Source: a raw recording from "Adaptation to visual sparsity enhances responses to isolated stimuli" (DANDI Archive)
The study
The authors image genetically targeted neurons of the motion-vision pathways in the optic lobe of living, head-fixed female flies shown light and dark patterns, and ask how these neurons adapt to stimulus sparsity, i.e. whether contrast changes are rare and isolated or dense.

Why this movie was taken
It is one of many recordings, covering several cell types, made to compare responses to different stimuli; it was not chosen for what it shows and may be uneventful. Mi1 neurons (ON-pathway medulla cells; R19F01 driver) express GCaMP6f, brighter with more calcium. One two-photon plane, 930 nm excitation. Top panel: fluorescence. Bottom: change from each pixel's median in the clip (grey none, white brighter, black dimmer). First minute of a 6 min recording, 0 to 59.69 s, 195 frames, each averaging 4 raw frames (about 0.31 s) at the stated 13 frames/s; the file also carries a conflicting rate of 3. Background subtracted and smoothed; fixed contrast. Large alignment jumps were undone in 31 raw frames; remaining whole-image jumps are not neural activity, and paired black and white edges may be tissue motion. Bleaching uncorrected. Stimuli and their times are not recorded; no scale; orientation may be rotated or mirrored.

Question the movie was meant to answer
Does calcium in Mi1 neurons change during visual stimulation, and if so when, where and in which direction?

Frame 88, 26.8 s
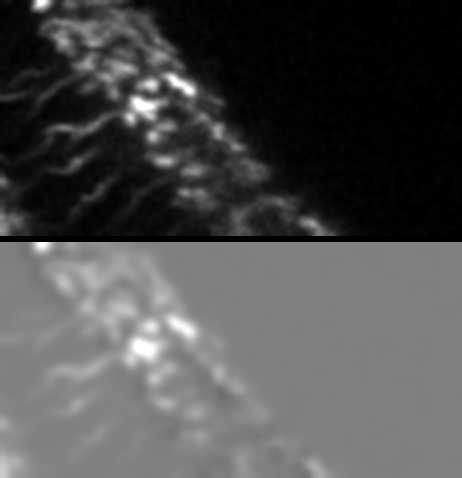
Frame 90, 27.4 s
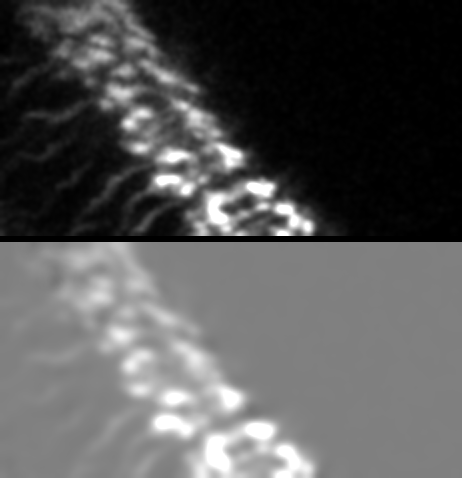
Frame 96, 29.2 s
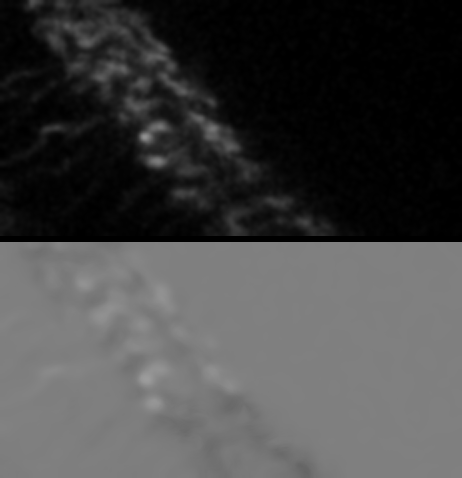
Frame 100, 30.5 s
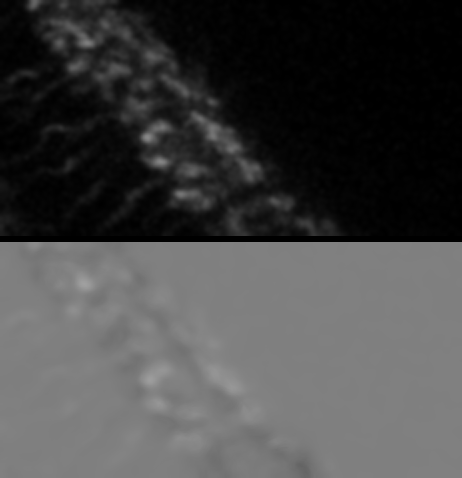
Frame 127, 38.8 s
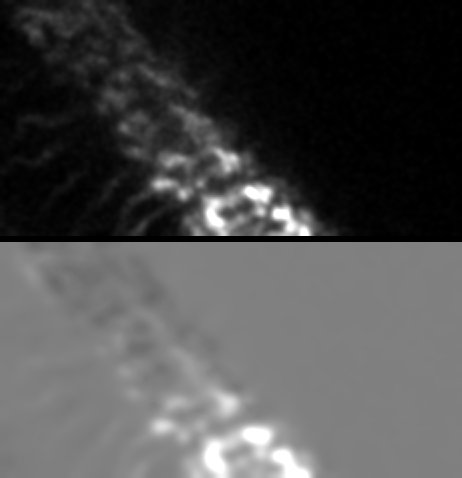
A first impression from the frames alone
The four waves fall into two kinds: two fast and partly simultaneous, two slower and cleanly ordered in opposite directions. The 26.5 to 27.4 s wave starts in mid-strip arbors, with the upper end joining early. The 38.5 to 39.7 s wave starts at the ring, but the upper arbors rise almost together. The 45.2 to 46.8 s and 55.4 to 56.9 s waves take about 1.5 s and are near mirror images in order. A single edge speed could give both kinds if edges cross the retinotopic strip at different angles: an edge moving along the strip gives a slow ordered wave, while an edge moving obliquely or across it reaches many columns nearly together. This would explain the irregular first two waves without adding a separate widespread brightening. Four edge directions is a guess.

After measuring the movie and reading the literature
Four calcium sweeps pair up as opposite directions
In one fly, four sweeps of calcium along a strip of visual neurons had the order expected if bright edges moved back and forth along two different directions, although the stimulus was not recorded and each sweep was seen only once.

Two checks the claim needs could not be run: there is no stimulus log, and each direction occurs once in this minute. What follows is therefore timing that is seen, plus a cause that is inferred, in one fly.

Mi1 cells form one column each of the fly's medulla, and neighbouring columns view neighbouring points in space, so a moving bright edge should light them in sequence. The first reader saw two fast, partly simultaneous waves and two slow, oppositely ordered ones.

I re-registered the movie, because the image jumps about 24 displayed pixels along the strip with each wave, and timed calcium rises in bins. 4 of 4 waves are ordered, with slopes of +0.62, -0.69, -1.11 and +0.77 s along the strip. 7 of 7 earlier pulses rise almost together by the same half-rise measure (within 0.08 s), though their centroids are noisier. The speed classes do not hold: wave four takes 0.66-0.82 s, close to the first two at about 0.6 s, and no wave's activation spans 1.5 s. Shape separates them better. Waves three and four progress through the whole strip; waves one and two progress only in the lower half and are near-simultaneous or irregular above.

The reader missed that waves one and two are also near mirror images (r -0.94), so the four can be read as two opposite pairs. That pairing is not unique: waves two and four match as well by half-rise, and one mode explains 95% of timing variance. The support for two axes is the remainder. After rescaling the wave three/four profile, leftovers of wave one and reversed wave two agree (r 0.82 half-rise, 0.57 centroid). Simulated recordings with one axis and two speeds gave leftovers this large and this shared in at most 0.1% of runs, assuming 0.05 s timing noise; sharing alone reached only p 0.046-0.084 by centroid. Correcting brightness changes between image positions did not remove it. Frame averaging and image jumps could distort the shape a little, but not create the waves.

In another fly 8 of 8 waves alternate direction about every 6 s, on one axis. The two-kind pattern repeats in 0 of 3 other movies.

The nearest paper opened reports that Mi1 rows are not straight and map non-uniformly onto viewing directions, and moving edges in four directions are a standard probe. The result is ordinary retinotopy: probably bright edges in two opposite pairs, with no extra brightening needed. Edge direction, equal speed and the source paper's own stimulus list remain unverified.

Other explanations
1. Same axis, different edge speeds (about 18%). FOR: one mode holds 95% of variance; scale 0.64-0.69; w2 fits w4 as well as w3 does. AGAINST: rescaling rarely gives the shared upper-strip residual in simulation, though that depends on assumed noise, and centroid sharing alone is not significant with smooth noise (p 0.084).
2. Image jump, frame averaging or gain change causing the shape difference (about 6%; waves themselves below 1%). FOR: jumps of about one bin occur with the waves; frames averaging four raw frames across a jump are blurred; bins change brightness by -10% to +19% between positions. AGAINST: the shared residual survives gain correction, common pixels and +/-4 px shifts.
3. Widespread synchronous brightening added to a wave (about 4%). FOR: upper strip rises nearly together in w1 and w2. AGAINST: not needed; it would have to come early in w1 and late in w2.
4. Spontaneous spread (about 2%). FOR: stimulus times are unrecorded. AGAINST: direction reverses, and alternates about every 6 s in another fly.

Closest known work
Nearest: PMC12488493 (opened by keyword passages). Same: Mi1 cells are columnar and retinotopic; their rows are not generally straight and columns map non-uniformly onto viewing directions, which predicts ordered and possibly bent edge-crossing times. Differs: anatomy, no Mi1 calcium timing. Left as new: only this one recording's wave timing.
PMC13211874 (opened by passages): ON and OFF edges in four or eight directions at 20 deg/s as a probe; Mi1 GCaMP6f responds to light onset. Differs: passages read do not plot activation order across columns.
PMC6823504 (opened by passages): Mi1 two-photon imaging at about 13 Hz using pixel timing; full-field stimuli, ArcLight/iGluSnFR.
PMC5047565 (opened by passages): cardinal versus diagonal motion in T4/T5 terminals; not Mi1 timing.
PMC8371135 (opened by passages): bar receptive fields in Tm9 and other cells.
PMC7744102 (opened by passages): defines retinotopy, studies LC6.

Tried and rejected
Straight-line fits alone: hide the upper-strip plateau. Timing range as a classifier: w4 is not clearly slow. Pairing by correlation alone: not decisive. One-axis, two-speed simulation: rarely reproduces the data, but rests on assumed noise. Per-bin gain correction and common pixels: shape difference remains. Unregistered frames: same directions, less reliable shape, residual r 0.43 half-rise and 0.65 centroid. Second axis in rec_16123922: one dominant mode, 84-90%. Dark-edge dips: dips mostly follow bright events; not pursued. Source paper searches failed.

